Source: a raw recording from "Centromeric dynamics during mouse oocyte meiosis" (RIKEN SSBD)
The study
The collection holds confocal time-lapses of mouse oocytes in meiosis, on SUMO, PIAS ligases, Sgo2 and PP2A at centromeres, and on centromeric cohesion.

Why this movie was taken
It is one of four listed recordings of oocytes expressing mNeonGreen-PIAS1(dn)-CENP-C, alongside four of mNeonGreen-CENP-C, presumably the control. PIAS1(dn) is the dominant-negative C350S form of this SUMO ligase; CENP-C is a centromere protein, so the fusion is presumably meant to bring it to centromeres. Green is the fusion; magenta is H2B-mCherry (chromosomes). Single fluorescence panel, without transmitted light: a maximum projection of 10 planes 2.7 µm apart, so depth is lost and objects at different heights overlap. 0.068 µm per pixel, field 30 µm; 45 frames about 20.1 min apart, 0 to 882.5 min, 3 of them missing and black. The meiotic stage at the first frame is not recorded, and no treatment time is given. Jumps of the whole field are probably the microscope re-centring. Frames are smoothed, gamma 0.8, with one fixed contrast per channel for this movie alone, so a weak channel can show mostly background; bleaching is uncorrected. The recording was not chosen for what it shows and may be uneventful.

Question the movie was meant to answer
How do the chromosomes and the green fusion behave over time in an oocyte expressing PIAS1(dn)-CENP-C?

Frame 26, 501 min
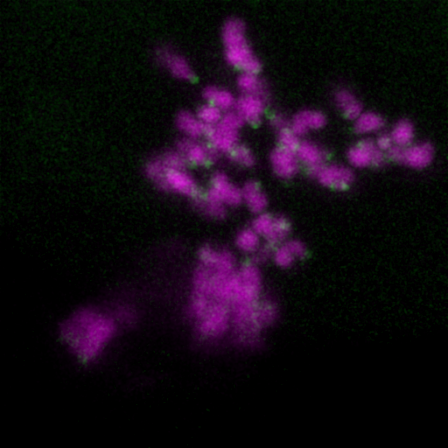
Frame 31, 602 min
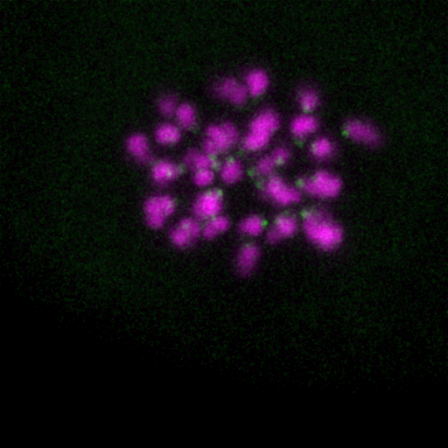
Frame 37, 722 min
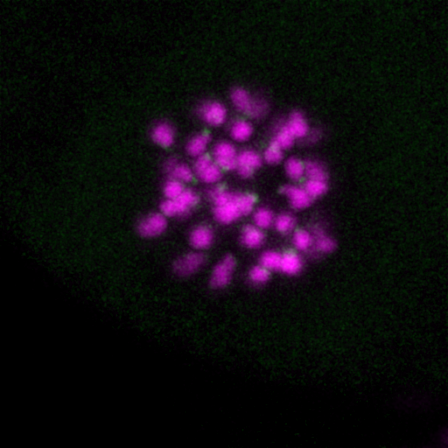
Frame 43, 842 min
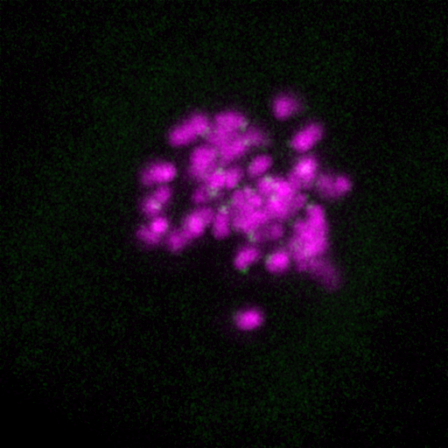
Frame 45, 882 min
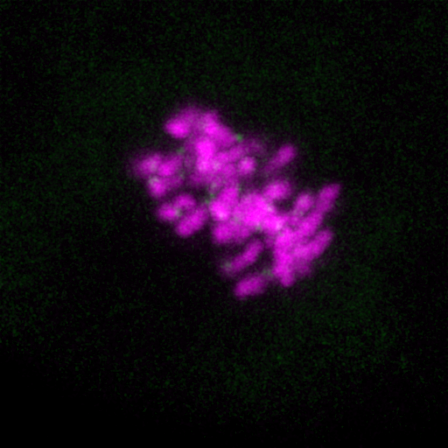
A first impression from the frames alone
More than 20 chromosome bodies, mostly single-focus, suggest sister chromatids separate before metaphase II. Seen: from 501 min the egg-side group resolves into more than 20 bodies (about 27-33 lobes by the notes), many short, isolated and with at most one visible fusion focus. Meiosis I chromosomes had divided without visible laggards. Known: a normal egg keeps 20 dyads, each with a sister centromere pair; Sgo2/PP2A protects centromeric cohesin at anaphase I. Inference: 27-33 bodies would mean about 7-13 dyads have split if the egg received 20. The count does not clearly climb from 602 to 762 min, which favours a burst around anaphase I or meiosis II entry over steady loss. The CENP-C-only oocyte with about 21 two-focus bodies points toward the PIAS1(dn) part. Splayed arms, unequal inheritance and dim foci remain alternatives.

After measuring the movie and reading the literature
Egg chromosomes split early after first division
In the one clearly resolved egg carrying a disabled SUMO enzyme at its centromeres, 26 to 30 chromosome pieces were counted after the first division, many of them small, against 19 to 22 in one well-resolved control egg, as if some sister chromatids had come apart too early.

A mouse egg should leave meiosis I with 20 dyads, each a pair of sister chromatids with two neighbouring centromere dots (established knowledge). The decisive tests, three-dimensional counts, spreads and cohesin staining, cannot be run on this copy, and no catalytically active PIAS1 fusion is listed. What follows rests on projections of few oocytes.

In the open rosettes at 602-762 min, with the polar body out of view, the egg shows 26-30 bodies in all 8 frames; the same code gives 19-22 in 7 frames of the CENP-C-only oocyte L7. Main stays above L7 at every segmentation setting. In meiosis I of the same oocyte, where 20 bivalents are expected, the code gives 15-24, so single counts carry an error of about five. The extra bodies are small: 12-18 per frame hold under 3% of the egg's histone signal, against 0-4 in L7. Chromosome lengths predict about 1 for intact dyads and 13.5 if eight have split. Projection usually merges objects and lowers counts, so it is unlikely to have made the excess, though it could cut a bent body in two.

The one-dot claim is weaker. At a middle threshold one-dot bodies are 50% in main and 34% in L7, but at a low threshold the difference nearly disappears and main has more dots in total. Extra whole chromosomes are therefore disfavoured by size rather than by dot number, and the histone ratio between divisions cannot decide.

A second oocyte of this construct, L14, also has many small bodies (8-16 per frame) but is crowded; control L8 has 17-19 bodies and 1-3 small ones soon after division. So small bodies abound in 2 of 2 PIAS1(dn) oocytes that reached meiosis II and in 0 of 2 testable controls. L24 shows no anaphase I in the frames viewed and L18 divides too late. Two against two does not prove cause.

The simplest reading is that about 7-11 dyads came apart into single chromatids between anaphase I and 602 min. The number and size of bodies are seen; chromatid identity is inferred; cohesin loss, exact timing and mechanism are untested here.

It is not new. The matching paper, Ding et al. 2018, says in its title that the post-anaphase SUMO pathway maintains centromeric cohesion between meiosis I and II. I could not open it. The nearest paper that I opened, PMC12436617, credits SUMO and PIAS with this role, citing it, and finds single sister chromatids by another route. The reader has rediscovered the phenotype that the movie appears made to show; only the counts are added.

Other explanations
1) Splayed dyad arms or projection overlap counted wrongly: projection tends to merge bodies and lower counts, and the same code gives 19-22 in L7; it could still cut a bent or long body in two; about 7%. 2) Extra dyads from unequal division or polar-body chromosomes, which lie close at 501-542 min: slightly higher focus totals at low thresholds speak for it; the small size of the added bodies speaks against it. Egg/MI H2B ratio 0.71 main, 1.06 L7, 0.82 L14, 0.62 L8 (one MI frame) cannot decide; about 6%. 3) Dim or out-of-plane sister foci imitating one-focus bodies: likely contributes, because crowded control L8 also has only 26% two-focus bodies, but does not explain number or size. 4) Oocyte variation, injection or phototoxicity as cause instead of the construct: not excluded, about 15%. 5) Slow cohesion fatigue in meiosis II: no clear climb from 602 to 762 min, but the onset is hidden.

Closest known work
Nearest opened: PMC12436617 (passages read): credits SUMO/PIAS with keeping pericentromeric cohesin after anaphase I (citing Ding 2018) and itself finds many single sister chromatids in metaphase II when separase escapes cyclin B1 inhibition; same outcome and window, different perturbation. Ding et al. 2018 (not openable): apparently the source, same perturbation and conclusion. PMC5454377 (opened, passages): premature sister separation in meiosis II eggs, 63% old against 8% young mice, through low securin; different cause. PMC8629431 (opened, passages): separase cleavage of centromeric REC8 in meiosis I ends protection; no SUMO match. PMC9194678 (opened, passages): cites Ding 2018; SUMO and PML bodies in oocytes. PMC5612927 (search opening only): Mps1 and Sgo2 protection. PMC8013787, PMC7617652, PMC11496499 (searched inside for SUMO or cohesion terms, no match). Left as new: only the per-frame counts in this oocyte.

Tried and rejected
First foci detector: picked up chromatin noise, about 3 foci per control body. Equal total foci as proof against extra dyads: dropped, depends on threshold. Egg/MI H2B ratio: 0.62-1.06 across oocytes, uninformative. Dating the split from frames 26-29: polar-body chromatin and overlap enter the mask. Foci in L14 as replication: not used, because crowded control L8 looks alike.

